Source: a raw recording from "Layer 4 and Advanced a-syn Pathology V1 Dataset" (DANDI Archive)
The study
Alpha-synuclein preformed fibrils, which seed Lewy-like aggregates, were injected into mouse primary visual cortex (V1). Neuronal calcium was then imaged in vivo, in layer 4 at 3-6 months after injection and, in other mice, at an advanced stage of pathology.

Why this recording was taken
It is one of many runs in the collection, not chosen for its content. It shows live Scnn1a-Cre:GCaMP8s mouse 1085 at 3 months; whether this mouse got fibrils or was a control is not stated. The run is labelled DG, read as drifting gratings; stimulus times are not stored. Two-photon imaging of GCaMP8s, mainly in layer 4 excitatory neurons, brightens when they fire; it does not label aggregates. Left: fluorescence. Right: the same field as dF/F above each pixel's 30th percentile, 0% (black) to +119% (white); fine speckle is noise and embossed edges are motion. The clip has 150 frames over 59.6 s, each averaging 4 raw frames acquired at 10 Hz, so brief events are blurred. It is an excerpt (raw frames 731-1330 of 1500), rigidly aligned, smoothed and downsized. Contrast is fixed within this clip. Imaging depth and scale are not recorded.

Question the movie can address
Which cells, if any, change in brightness during the run, when, and how are any changes distributed across the field and in time?

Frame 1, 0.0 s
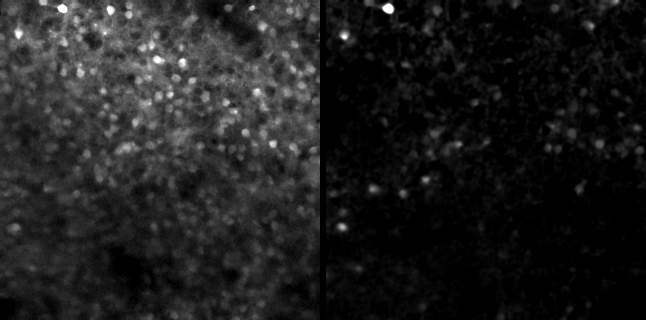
The cells here are mostly layer 4 excitatory neurons of mouse V1, the main cortical recipients of visual input relayed through the thalamus. When one fires, calcium enters through voltage-gated channels and binds GCaMP8s, so its soma brightens and then dims as calcium is pumped out. In healthy mouse V1, a drifting grating drives neurons that prefer its orientation and direction, and neighbours often differ in preference, so responses should be sparse and intermingled. The study asks whether alpha-synuclein pathology alters such activity, but this mouse's treatment is unknown and aggregates are not labelled, so the run can show only who is active and when.

At this moment the network is sparsely active. Many somata are visible in the densely labelled part of the field, yet only a few stand clearly above their own baseline: one very strongly, a handful moderately, including several scattered through the dimmer tissue, and a looser group weakly. Resting brightness therefore does not predict activity; it also depends on expression, focus and optical access. The dark, elongated gap among the bright cells is probably a blood vessel or its shadow. Because the excerpt starts mid-run, these elevated cells may be firing now or still clearing calcium from earlier spikes.

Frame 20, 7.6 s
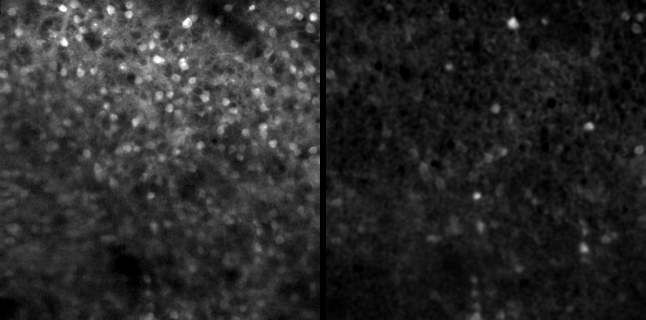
The active set has turned over, and the network has passed through several shared rises separated by lulls. Most initially elevated neurons fell back within about 2.4 s. The strongest stayed at the top of the display range to 2.8 s and had lost more than half its signal by 5.2 s, so it probably kept firing early on. Signal between somata rose briefly at 0.8 s, when motion edges make it less certain, at 3.2 s mainly in the dimmer tissue, and at 6.0 s. From 6.0 s a different, scattered set brightened, led by one mid-field neuron that had already dimmed by 7.6 s as others took over, including one beside the vessel-like gap. Such brief, staggered responses would fit neurons with different stimulus preferences, but spontaneous firing is equally possible.

At 7.6 s the tissue between somata rises weakly again across the field, while some somata remain dark against it. That argues against a uniform brightness change and suggests activity in many axons and dendrites, perhaps driven by a stimulus or arousal, although a small focus shift could contribute.

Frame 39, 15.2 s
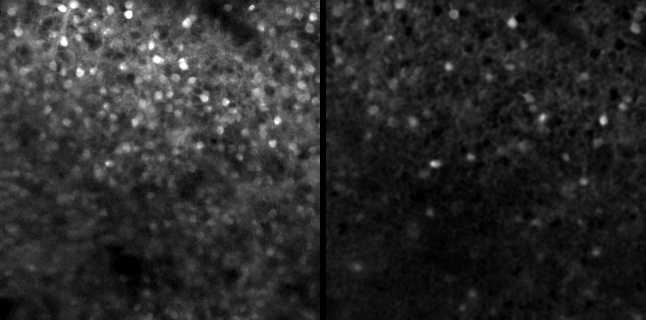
The network is cycling between widespread activation and quieter spells, while individual neurons follow their own timing. The signal between somata collapses by 8.4 s, returns at 10.0-10.8 s, falls to baseline by 12.8 s and jumps up again at 14.4 s, already easing by 15.2 s. This latest rise is stronger in the densely labelled tissue than in the dimmer half. Repeated stimuli or fluctuating arousal could drive such waves of axonal and dendritic calcium; crescent-edged cells at 12.8 and 14.4 s show motion, so the onset of the last wave is less certain.

The neuron beside the vessel-like gap stays bright through 14.8 s, even in the lulls, then weakens, so it probably fired repeatedly rather than once. Another neuron peaks at 10.0-10.8 s, fades by 12.8 s and recovers at 14.0 s, showing renewed firing. A mid-field cell weakly raised at 11.2 s returns more strongly at 15.2 s, whereas another builds up during the 12.8 s lull and is close to the top of the display range at 13.6-14.0 s. Such mixed timing fits differing tuning, but without stimulus times cannot establish it.

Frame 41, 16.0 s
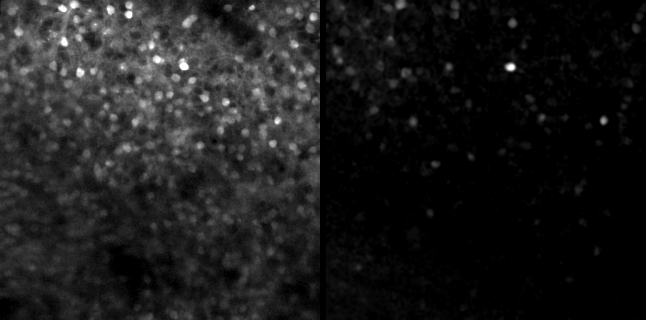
The field-wide activation collapses within 0.8 s, and one neuron fires strongly as it ends. Signal between somata is already weaker at 15.6 s and is near baseline across most of the field by 16.0 s, lingering mainly around somata in one corner of the densely labelled tissue. This speed fits calcium clearing from axons and dendrites once shared input stops; the tissue stays in register, so movement is an unlikely cause.

The neuron now brightest is the one that was strong during the preceding lull. It had dipped to about half that level by 15.2 s, then climbed through 15.6 s to the top of the display range, so it fired again. Its rise against the falling background points to its own burst of spikes rather than spill-over from surrounding processes. A mid-field cell among the leaders at 15.2 s fades sharply, so its firing was probably brief, while another neuron dims only modestly and may still be spiking. Such opposite timing suggests cell-specific drive, perhaps a stimulus change, but tuning remains untested.

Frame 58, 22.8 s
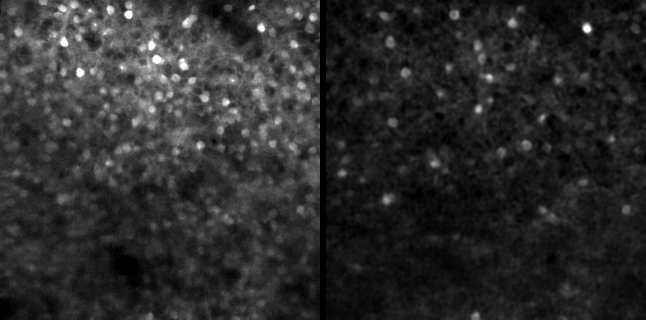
The network sinks into its deepest lull so far, then re-engages within 1.2 s. The neuron that fired at 16.0 s stays strong through 18.4 s and fades to a trace by 21.6 s, so it probably kept firing until about 18.4 s. Weak shared rises pass at 18.0-18.8 s and again at 19.6-20.0 s; at 19.2 s, between them, another neuron brightens along with thin processes radiating from its soma, probably its own dendrites carrying calcium.

By 21.6 s almost every cell is near baseline, except one in the dimmer tissue that has just brightened and stays active at 22.8 s. It therefore began before the shared wave. From 22.0 s the neuropil rises again, most in the densely labelled tissue, along with many scattered somata, led by a different neuron on the far side of the vessel-like gap. Dark somata within the raised neuropil again suggest widespread axonal and dendritic input with only some cells firing strongly. A new grating or an arousal shift could trigger this.

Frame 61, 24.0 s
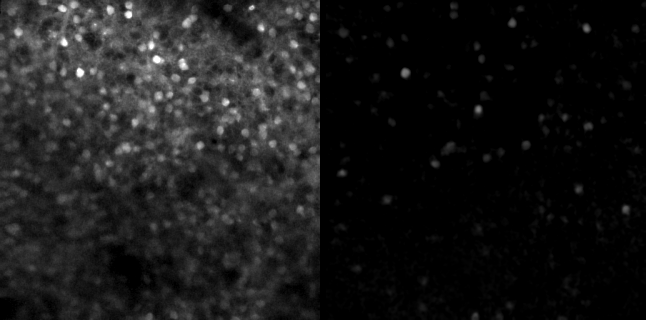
The shared wave peaks and ends within this interval, leaving a scattered set of neurons active on their own. Signal between somata spreads further into the dimmer tissue at 23.2 s, drops sharply by 23.6 s and is at or below baseline almost everywhere by 24.0 s. This repeats the collapse seen near 16.0 s and fits axons and dendrites clearing calcium after common input stops. The tissue stays in register through the fall, so a focus shift is an unlikely cause.

Individual somata do not follow one time course. The neuron beside the vessel-like gap fades steadily, while one in the densely labelled tissue holds its peak to 23.6 s, as the neuropil falls, and remains among the strongest at 24.0 s. It probably kept firing past the shared peak. Many other somata dim but stay above baseline, probably through residual calcium or weaker firing, and one in the dimmer tissue newly brightens at 24.0 s, suggesting separate drive.

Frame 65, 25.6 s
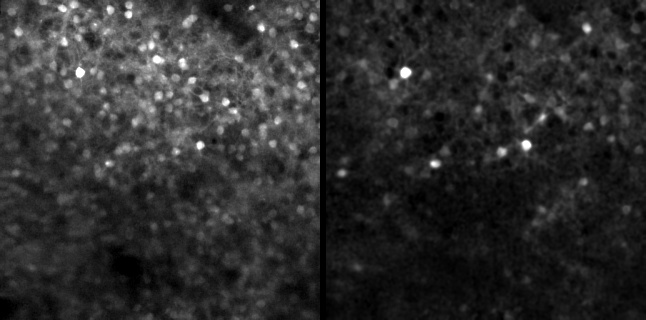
The network re-engages after less than a second of quiet, this time with a few neurons firing much harder than their neighbours. Most somata are still dim at 24.4 s. By 24.8 s the neuropil is rising, mainly in the densely labelled tissue, and it strengthens through 25.6 s around somata that stay dark. One of the brightest neurons at 24.0 s dips, then climbs to the top of the display range by 25.2 s, so it fired again; thin processes leaving its soma are probably its dendrites carrying calcium.

Other neurons join in sequence near the border with the dimmer tissue: one is strong by 25.2 s, two more by 25.6 s, and an elongated process near them brightens too. The neuron beside the vessel-like gap also recovers. This staggering suggests cell-specific drive on top of shared input, from a grating or arousal.

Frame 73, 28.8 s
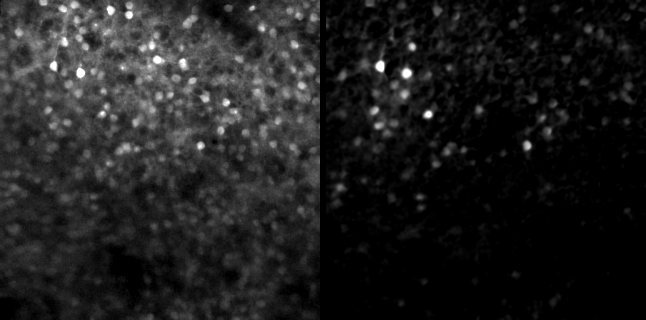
The network passes through a wave led by the dimmer tissue, and then a local group of neurons in the densely labelled tissue switches on almost together. The neuropil collapses by 26.0 s while the strong somata persist. It then recovers and by 27.2 s is at least as strong in the dimmer tissue as in the dense part, with several somata there brightening. Meanwhile the neurons near the border decline at different rates. The long-active neuron stays bright throughout, so it is probably still firing.

Between 27.6 and 28.4 s, several of that neuron's neighbours brighten, one of them intensely and with a thin process, probably a dendrite, leaving its soma. The surrounding neuropil rises most near this group as it falls in the dimmer tissue, consistent with shared local input or recurrent excitation, perhaps among similarly tuned cells. By 28.8 s most of that neuropil signal is gone but the somata remain bright, so they are not simply picking up its signal. Embossed edges show motion at 28.8 s, so a focus shift may exaggerate the neuropil's fall. The neuron beside the vessel-like gap has faded, so the active set has turned over again.

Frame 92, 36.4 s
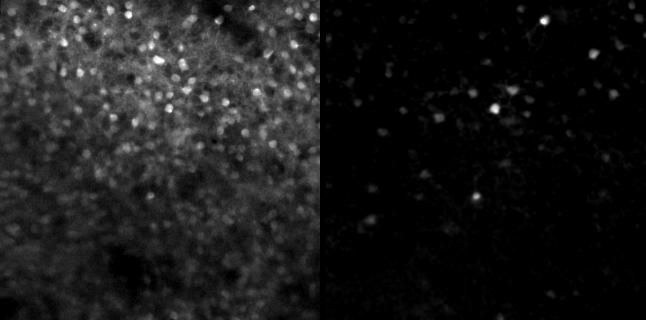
The network passes from the local burst through a field-wide wave into a very deep lull, then re-engages around a different set of neurons. After a quiet gap at 29.2-29.6 s, the neuropil rises at 30.0 s even in the dimmer tissue and stays up for about 2 s. The burst group dims unevenly: its most intense member is fading but still clear at 30.0 s, two others brighten again with the wave, and the long-active neighbour stays strong to 31.2 s and leaves only a trace at 34.0 s, so it probably kept firing longer. A mid-field neuron with a bright process, probably a dendrite, joins at 30.0 s and is weaker by 31.2 s.

The wave ends abruptly at 32.4 s, and by 34.0 s nearly all somata and neuropil are at baseline, suggesting that shared drive and local firing both subsided. A neuron beside the vessel-like gap fires first, near the top of the display range by 34.8 s while the neuropil is still quiet. At 35.2 s fine processes brighten around another, strongly firing mid-field neuron, and broader neuropil rises on one side of the field. Both somata outlast the neuropil at 36.4 s, when a cell in the dimmer tissue newly brightens. This shift in active cells could reflect a new grating or changing internal state.

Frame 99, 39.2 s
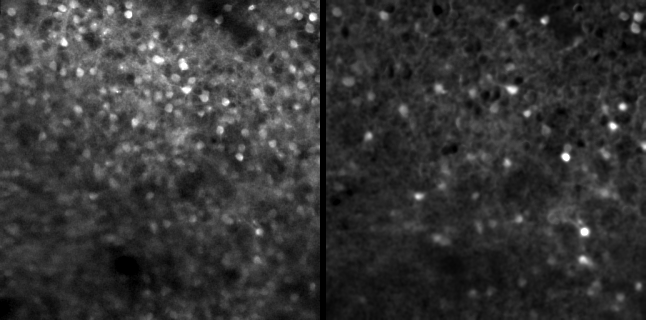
The network shifts its activity from mid-field neurons to a new group along one side of the field, extending into the dimmer tissue. After near silence between somata at 36.8 s, the neuropil recovers by 37.2-37.6 s, more on that side than the other, and two neurons there brighten. By 38.4 s a neuron near the border with the dimmer tissue has jumped to the top of the display range, though the neuropil has weakened, so its signal reflects its own firing. A neuron deeper in the dimmer tissue brightens with it and peaks by 38.8 s, and that cell's neighbour is strong by 39.2 s; an arching process near the first is probably a dendrite or axon.

Meanwhile, the earlier mid-field leader fades and the neuron beside the vessel-like gap declines, while another mid-field neuron strengthens as its fine processes light up. This staggered, regional handover suggests shared local input, perhaps from a new grating. At 39.2 s it is joined by the strongest field-wide neuropil rise so far, about 30% above baseline, with scattered somata left dark against it.

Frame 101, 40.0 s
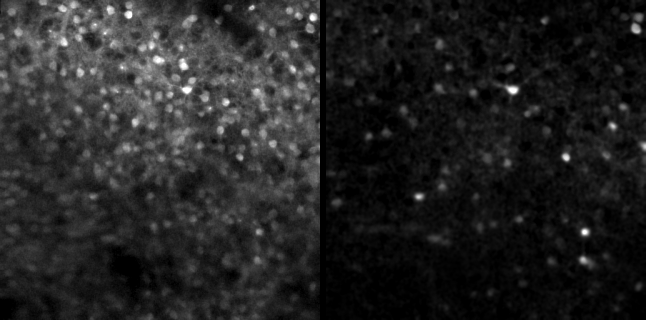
The shared wave subsides, but the neurons it left active shut down at different rates. Signal between somata falls from about 30% above baseline to about half that by 39.6 s and to under a third by 40.0 s, still just above baseline and lower in the dimmer tissue than in the dense part.

Along the recently recruited side, one neuron loses about half its signal and its neighbour weakens, while the strong neuron near the border and the two deeper ones fade only modestly. The arching process beside the deeper pair disappears before the somata do. Smaller compartments generally clear calcium faster because of their high surface-to-volume ratio, as shown for spines against their parent dendrites (PMC2034355), though a focus change could also hide the process.

The mid-field neuron does not follow the decline: its soma stays intense and its short processes stand out against the falling neuropil, so it is probably still firing. A neuron beyond the vessel-like gap brightens slightly, again suggesting cell-specific drive.

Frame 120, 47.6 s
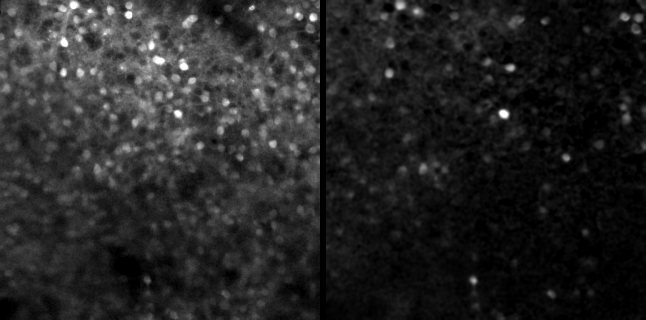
The network hands its lead from one mid-field neuron to its close neighbour while the neuropil cycles through two lulls with strong waves between and after them. At 41.2 s the signal between somata has vanished, yet the old leader and the deeper pair in the dimmer tissue stay bright. By 42.4 s the neuropil returns and the neighbour reaches the top of the display range. At 42.8-43.2 s the wave peaks across the field, and neurons along the recently recruited side fire again with it before it drops sharply at 43.6 s. The old leader then declines. The neighbour dims to little more than half through 44.0-45.2 s, rises again from 45.6 s and holds at the top by 47.6 s, so it fired again. Nearby neurons thus follow separate timing, as differing stimulus preferences might produce.

During the second lull, from 45.2 s, a neuron at the edge of the densely labelled tissue and a small cluster near the border brighten, fine processes lighting up near the first. The cluster peaks by 45.6 s, before the neuropil returns at 46.4 s, so its firing was not simply part of the shared wave, then fades. By 47.6 s the deeper pair has nearly gone silent, while the strong border neuron has recovered after dimming and another deep in the dimmer tissue has switched on. A changed grating or internal state could explain this turnover.

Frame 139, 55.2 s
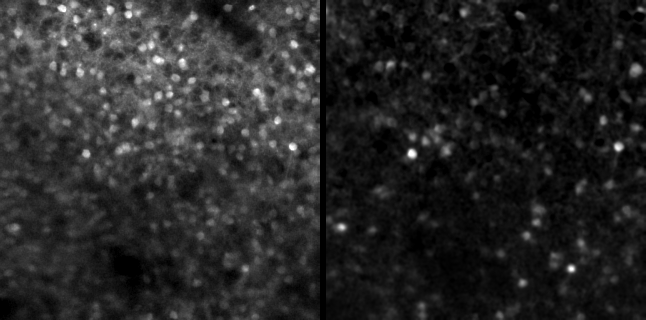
The network's activity moves from one persistent mid-field neuron into the dimmer tissue, where a loose group fires together. The leader stays at or near the top of the display range through the 48.8-49.6 s lull, which silences almost all neuropil, and on to 50.4 s, then fades to well under half by 52.8 s, so its firing probably tapered off. From 50.4 s neuropil recovers in both the dense and dimmer tissue and stays raised for about 2 s. As it does, a neuron in the dimmer tissue fires sharply; by 54.0 s that cell is weak and its close neighbour is stronger.

A different set flares at 52.8 s and mostly fades by 54.0 s. Strong motion edges at 52.4-54.0 s make its fine processes and brief changes uncertain. Some of the dimmer-tissue group is already active at 52.8 s, before the broad neuropil rise at 53.6-54.0 s; several members remain bright as that rise subsides, so their signal is not just neuropil. At 55.2 s one neuron brightens beside a neighbour that has just faded, and another lights up with a thin process, probably a dendrite. A new grating or shared local input could explain this regional shift, though focus may have changed too.

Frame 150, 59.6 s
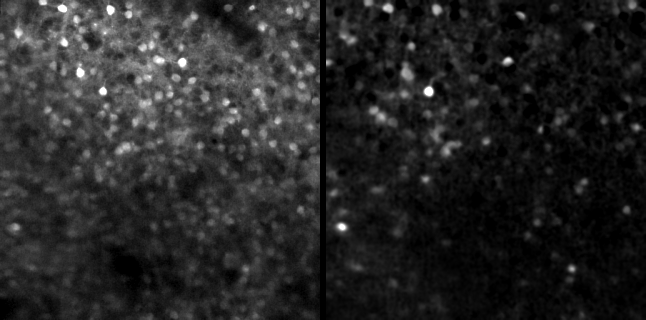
The network's activity returns from the dimmer tissue to the densely labelled tissue, through one lull and two further shared rises. The strong neuron near the border fades steadily from 55.2 s to little above its surroundings by 57.6 s. Meanwhile, a neuron in the densely labelled tissue brightens at 56.0 s and holds through the 56.8 s lull, so its firing began before the next shared rise.

By 57.6 s neuropil has recovered, first in the dense tissue; that neuron saturates the display and a thin process, probably a dendrite, lights up. Another soma and a close pair brighten at the same time. They remain active as the neuropil collapses at 58.4 s, while others join as it rises again at 58.8-59.2 s, suggesting shared input with cell-specific persistence. A cell deep in the dimmer tissue dims until 57.2 s, then recovers to the top of the range, so it probably fired again.

Across the clip, activity is sparse and staggered, with changing local groups over faster neuropil swings that recur about every 4 s. Such a rhythm would fit timed gratings, but without stimulus times or treatment identity, neither tuning nor a pathology effect can be inferred.

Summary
Layer 4 excitatory neurons in mouse V1 receive thalamic and recurrent cortical input. Spikes let calcium in, GCaMP8s brightens, and the signal fades as calcium is cleared. Over 59.6 s, activity runs on two timescales. Neuropil, the axons and dendrites between somata, rises and falls with a rhythm of about 4 s, often collapsing within 0.4-0.8 s, as near 16.0 and 24.0 s. Most of the sharpest collapses come without detectable tissue movement, so focus change is unlikely to explain them. Individual neurons fire sparsely and keep their own time, with some lasting through neuropil lulls.

Leadership moves between groups. Scattered cells are active at 0.0 s and a single strong neuron at 16.0 s. A local group in the densely labelled tissue fires around 28 s, and mid-field neurons with cells of the dimmer tissue at 37-40 s. A mid-field neuron then dominates at 46-50 s, the dimmer tissue at 53-55 s, and the densely labelled tissue again by 57.6-59.6 s. Timed gratings probably pace the shared waves: in five of six runs compared, from four mice, the strongest rhythm was also about 4 s, and its phase, counted from run start, was similar across the six. In layer 2/3, neuropil follows drifting gratings more reliably than somata do (PMC5519560). Which cells lead could reflect grating identity, arousal or recurrent excitation.

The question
The movie answers this partly. It shows that many neurons change brightness, that only a minority are strong at once, and that the active set turns over within seconds. Among 188 of the most variable somata, a median of 8 and at most 22 stood well above their surroundings at any moment. Strong cells are scattered at 0.0 and 16.0 s, locally grouped at 28.8 s, split between mid-field and dimmer tissue at 40.0 s, and widespread but uneven at 59.6 s. Neuropil changes are broader, correlated across the field and usually strongest in the densely labelled tissue, with exceptions such as 3.2 and 27.2 s.

It cannot give exact onsets or complete cell counts: averaging blurs brief events, and motion (mainly near 0.8, 28.8 and 52.4-54.0 s) and low baseline signal affect dF/F. Without stimulus times or treatment identity, tuning and pathology effects remain unresolved.

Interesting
1. Much of the active set at 0.0 s reappears at 59.6 s: 10 of 13 active somata, against none at 16.0 or 40.0 s. The two patterns correlate at 0.58, matched only by other comparisons of the clip's first second with its last frame. This could be one ensemble answering a repeated stimulus, or spontaneous recurrence. However, the tissue position at the start also resembles the end more than most of the middle, and the other runs show no recurrence at this interval. Confidence is moderate for the overlap and low for the cause. Test by correlating population activity across the full run with shuffled controls and logged stimuli.

2. Some somata strong at 16.0 or 40.0 s are dark against raised neuropil at 59.6 s. They may prefer another stimulus or be inhibited, but slight displacement of bright cells could also darken them. Confidence is low to moderate for the contrast and low for inhibition. Test with neuropil-corrected tuning and recordings of their inhibitory currents.

3. Some neurons stay bright for seconds across neuropil lulls, such as the mid-field leader from 46.4 to 50.4 s, whereas strong somatic signals typically halve in about 1.1 s as they fade. Sustained firing is therefore likely, but slow calcium clearance could contribute. In another fibril-seeded mouse cortex, activity and synchrony rose without a change in calcium-transient kinetics (PMC8643497). Confidence is moderate for persistence and low for cause. Test with simultaneous electrical recording, then post hoc aggregate staining.

